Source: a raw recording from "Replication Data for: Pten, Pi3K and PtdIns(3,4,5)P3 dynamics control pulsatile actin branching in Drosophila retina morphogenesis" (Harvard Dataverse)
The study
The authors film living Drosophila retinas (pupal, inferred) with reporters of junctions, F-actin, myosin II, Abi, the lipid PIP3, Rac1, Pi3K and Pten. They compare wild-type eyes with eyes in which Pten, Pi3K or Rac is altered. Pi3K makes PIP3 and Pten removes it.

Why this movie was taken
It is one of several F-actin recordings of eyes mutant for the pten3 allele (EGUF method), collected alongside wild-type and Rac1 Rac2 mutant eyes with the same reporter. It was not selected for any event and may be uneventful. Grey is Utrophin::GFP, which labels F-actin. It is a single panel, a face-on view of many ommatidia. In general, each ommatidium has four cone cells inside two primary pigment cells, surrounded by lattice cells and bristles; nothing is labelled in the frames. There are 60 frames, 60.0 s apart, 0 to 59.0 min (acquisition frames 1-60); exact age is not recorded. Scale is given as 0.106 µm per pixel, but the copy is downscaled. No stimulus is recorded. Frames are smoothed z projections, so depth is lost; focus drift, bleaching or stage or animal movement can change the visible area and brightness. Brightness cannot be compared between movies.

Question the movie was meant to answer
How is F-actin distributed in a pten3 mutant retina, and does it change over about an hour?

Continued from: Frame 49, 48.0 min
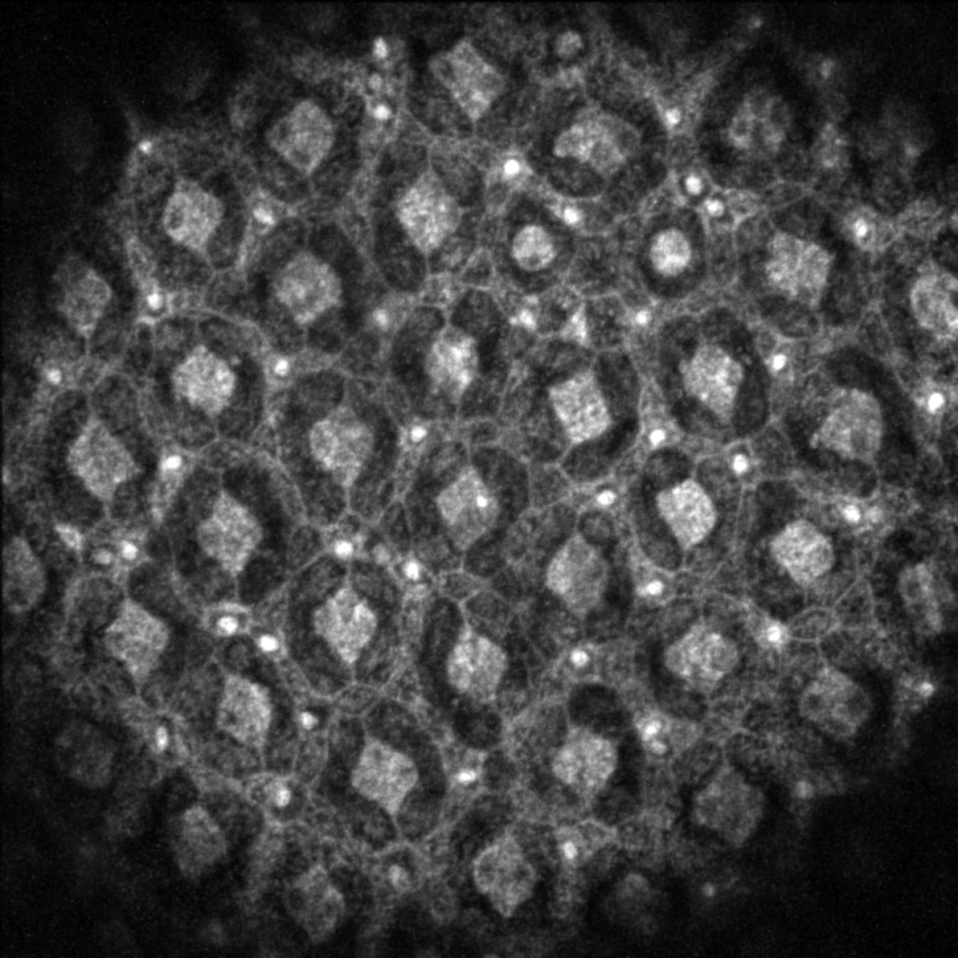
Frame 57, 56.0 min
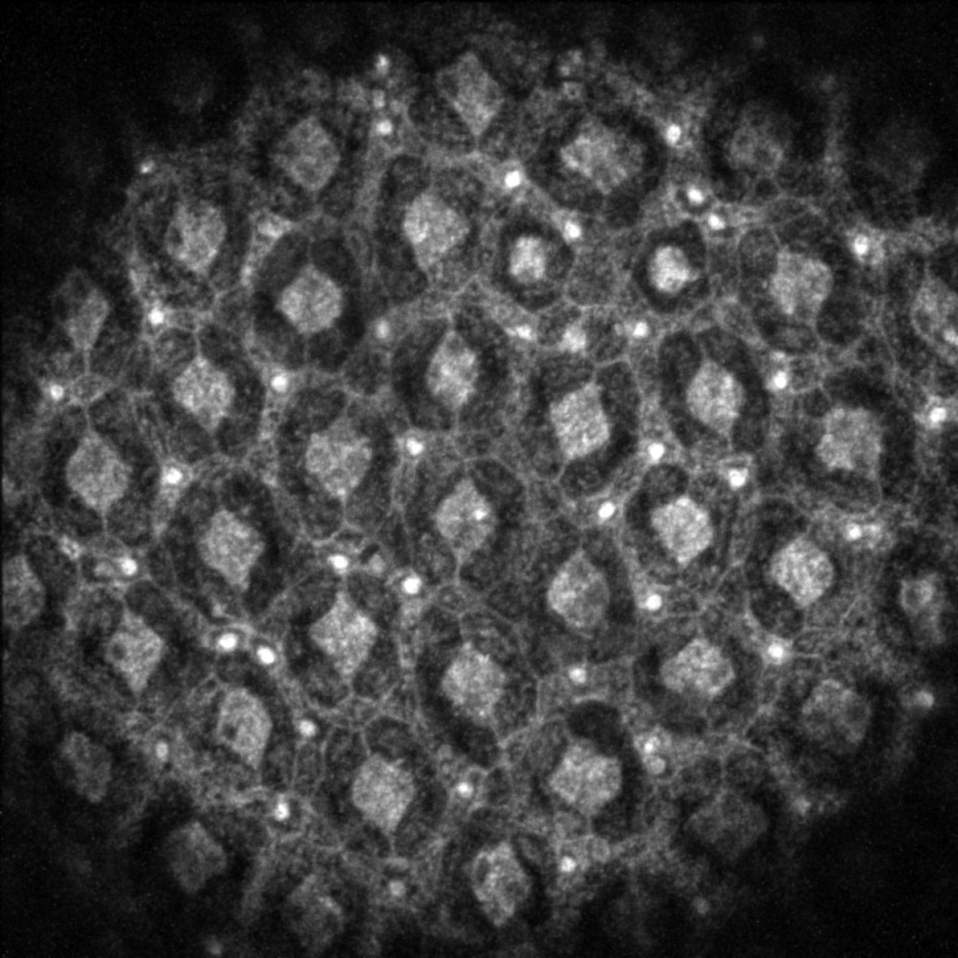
The small cone clusters keep their size but not their edges. The right-hand one pushes a bright actin streak out across its primary pigment ring at 51-52 min; a bright tip remains at 53 min, and the cluster is drawn out to a corner with a notch beside it at 55-56 min, so one projection lasts several minutes rather than flickering. The left one swells slightly to 52 min, shrinks back by about a fifth by 55 min and turns irregular. Local actin assembly or contraction probably acts there too; the streak could be a protrusion or an actin-rich contact under tension.

Elsewhere, the cone-pigment border keeps fluctuating. The blocky cluster turns squarer by 50 min and lengthens again by 54-56 min. Its right-hand neighbour goes from ragged to a smooth, tapered oval. The broad bright focus in the cluster above the central one fades by about 54 min, whereas the compact spot within the central cluster persists. The lattice patch below the small clusters holds its triangle to about 53 min, then looks rounder.

The actin-poor hole toward the lower left darkens, and a second opens in the adjacent cluster from about 49 min. Both lie where the field is dimming, so loss of the apex from the imaged slab is likelier than actin loss. Neighbours are kept, and the sheet's small common shift is sample movement, not tissue flow.

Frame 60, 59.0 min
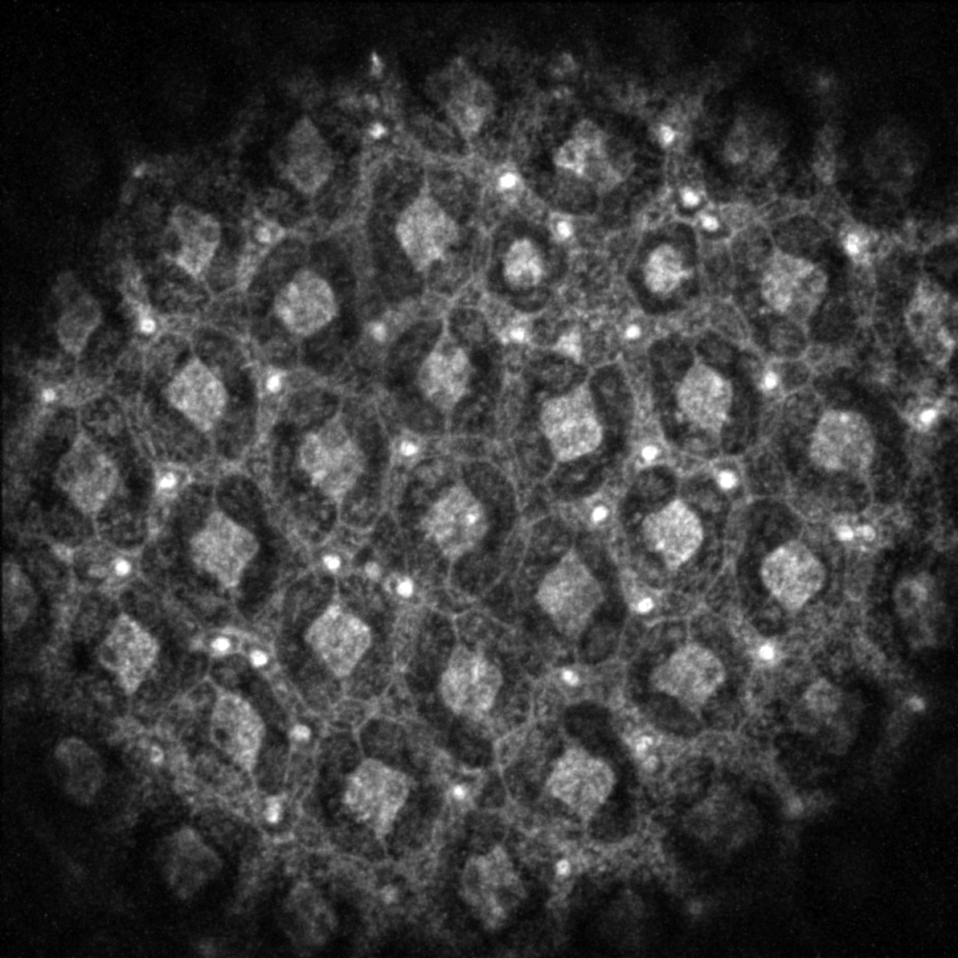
Most cone cells are still fluctuating against the primary pigment cells as the recording ends. The blocky cluster's sides draw in toward its upper corner, its right-hand neighbour turns from a tapered oval to a more angular diamond, and the central cluster with the persistent bright actin spot loses some of its taper. The right-hand small cluster withdraws its projection and smooths into a taller oval at 58 min, then extends it again at the same place by 59 min, which favours a real recurrent contact or protrusion there. The lattice patch below stays dense and sharpens from a rounder form into a triangle by 57-58 min. The actin-poor holes in the two lower-left cone clusters remain. The sheet's slight common shift and the dimmer outer ommatidia probably reflect movement or focus.

Over the hour, F-actin stays dense in cone cells and low in primary pigment cells, with no clear neighbour exchange, while contact shapes change within minutes at nearly constant patch area. A few changes do last: one cluster left of centre has rounded up since about 46 min and stays round, and the right-hand small cluster has lost the tall form it had at the start. Probably local contraction and branched-actin pushing keep trading off, but whether pten3 alters their strength or timing needs the wild-type comparison.

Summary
The pupal retina is an epithelium in which four cone cells sit inside two primary pigment cells, framed by lattice cells and bristles. Utrophin::GFP shows dense F-actin across the cone cells, little in the primary pigment cells, and a meshwork with thin cortical lines in the lattice. This layout lasts from 0 to 59 min with no clear neighbour exchange; cone cells normally take about 10 h for theirs [PMC8180261], and contacts between cone cells are hardly visible here.

Within it, the cone-pigment border keeps changing shape while patch area varies by only about 5%. One cone cluster right of centre goes from skewed to blocky by 5 min, shortens at 11-13 min and lengthens by 15 min. Nearby clusters change independently, so local forces are likely, probably contraction alternating with branched-actin pushing. Denser actin also appears inside some cone patches for minutes (26-36, 36-38 and 41-53 min in three clusters). A lattice patch gathers actin over the first 10 min and then keeps it. Focus steps between 18 and 19 min, brightening the rim, and the sheet shifts as a whole at 39-40 min. Two lower-left cone clusters show dark holes from about 43 and 49 min, probably because the imaged slab leaves their apices.

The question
The movie answers it largely. F-actin is concentrated in cone cells and presumed bristle cells, intermediate in the lattice and low in primary pigment cells. That distribution is stable over the hour, but its local shape is not. I see no lasting tissue-wide gain or loss of actin, though focus and fading limit brightness comparisons. Cone outlines fluctuate at least as much in two wild-type recordings, where edges are harder to trace, so the fluctuation is not peculiar to pten3. Two differences stand out: in this and a second pten3 recording actin fills the cone patch to a crisp edge, and presumed bristle spots are irregular and often paired; in the wild-type eyes cone actin is more clumped toward the centre with a ragged edge, and bristle spots are single and evenly spaced. With two eyes each and unknown ages, this suggests but does not show an effect of Pten. Neither PIP3 nor force was reported here.

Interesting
First, two neighbouring ommatidia keep cone patches about half the usual area, inside narrow pigment rings, throughout. The right-hand one goes from a tall oval to nearly round by about 25 min and sends a bright actin projection across its pigment ring at 51-57 min. A second pten3 recording and two wild-type ones have no patch this small, so it is not a regular pten3 feature. They could lack cone cells or have constricted apices. Lowering Pten enlarges fly wings [PMC4551486], so general overgrowth would not explain them. Junction labelling, cone-cell counts and z-stacks would test this.

Second, a bright spot inside one central cone cluster holds its place from 0 to 59 min while the surrounding border changes and other foci come and go. It may be a stable actin structure or an actin-rich cell contact; I am confident it persists, unsure what it is. Photobleaching recovery and co-imaging with a junction marker would help.

Third, the lattice patch below the small clusters brightens by about 40% against its surroundings between 0 and 10 min and then lasts, its later flicker no larger than that of nearby bristle spots. It looks like a lattice junction or small cell apex that gathered actin, though local depth could contribute. Imaging myosin II, Abi and PIP3 there in full z-stacks, then cutting the junction by laser, could separate contraction from assembly.

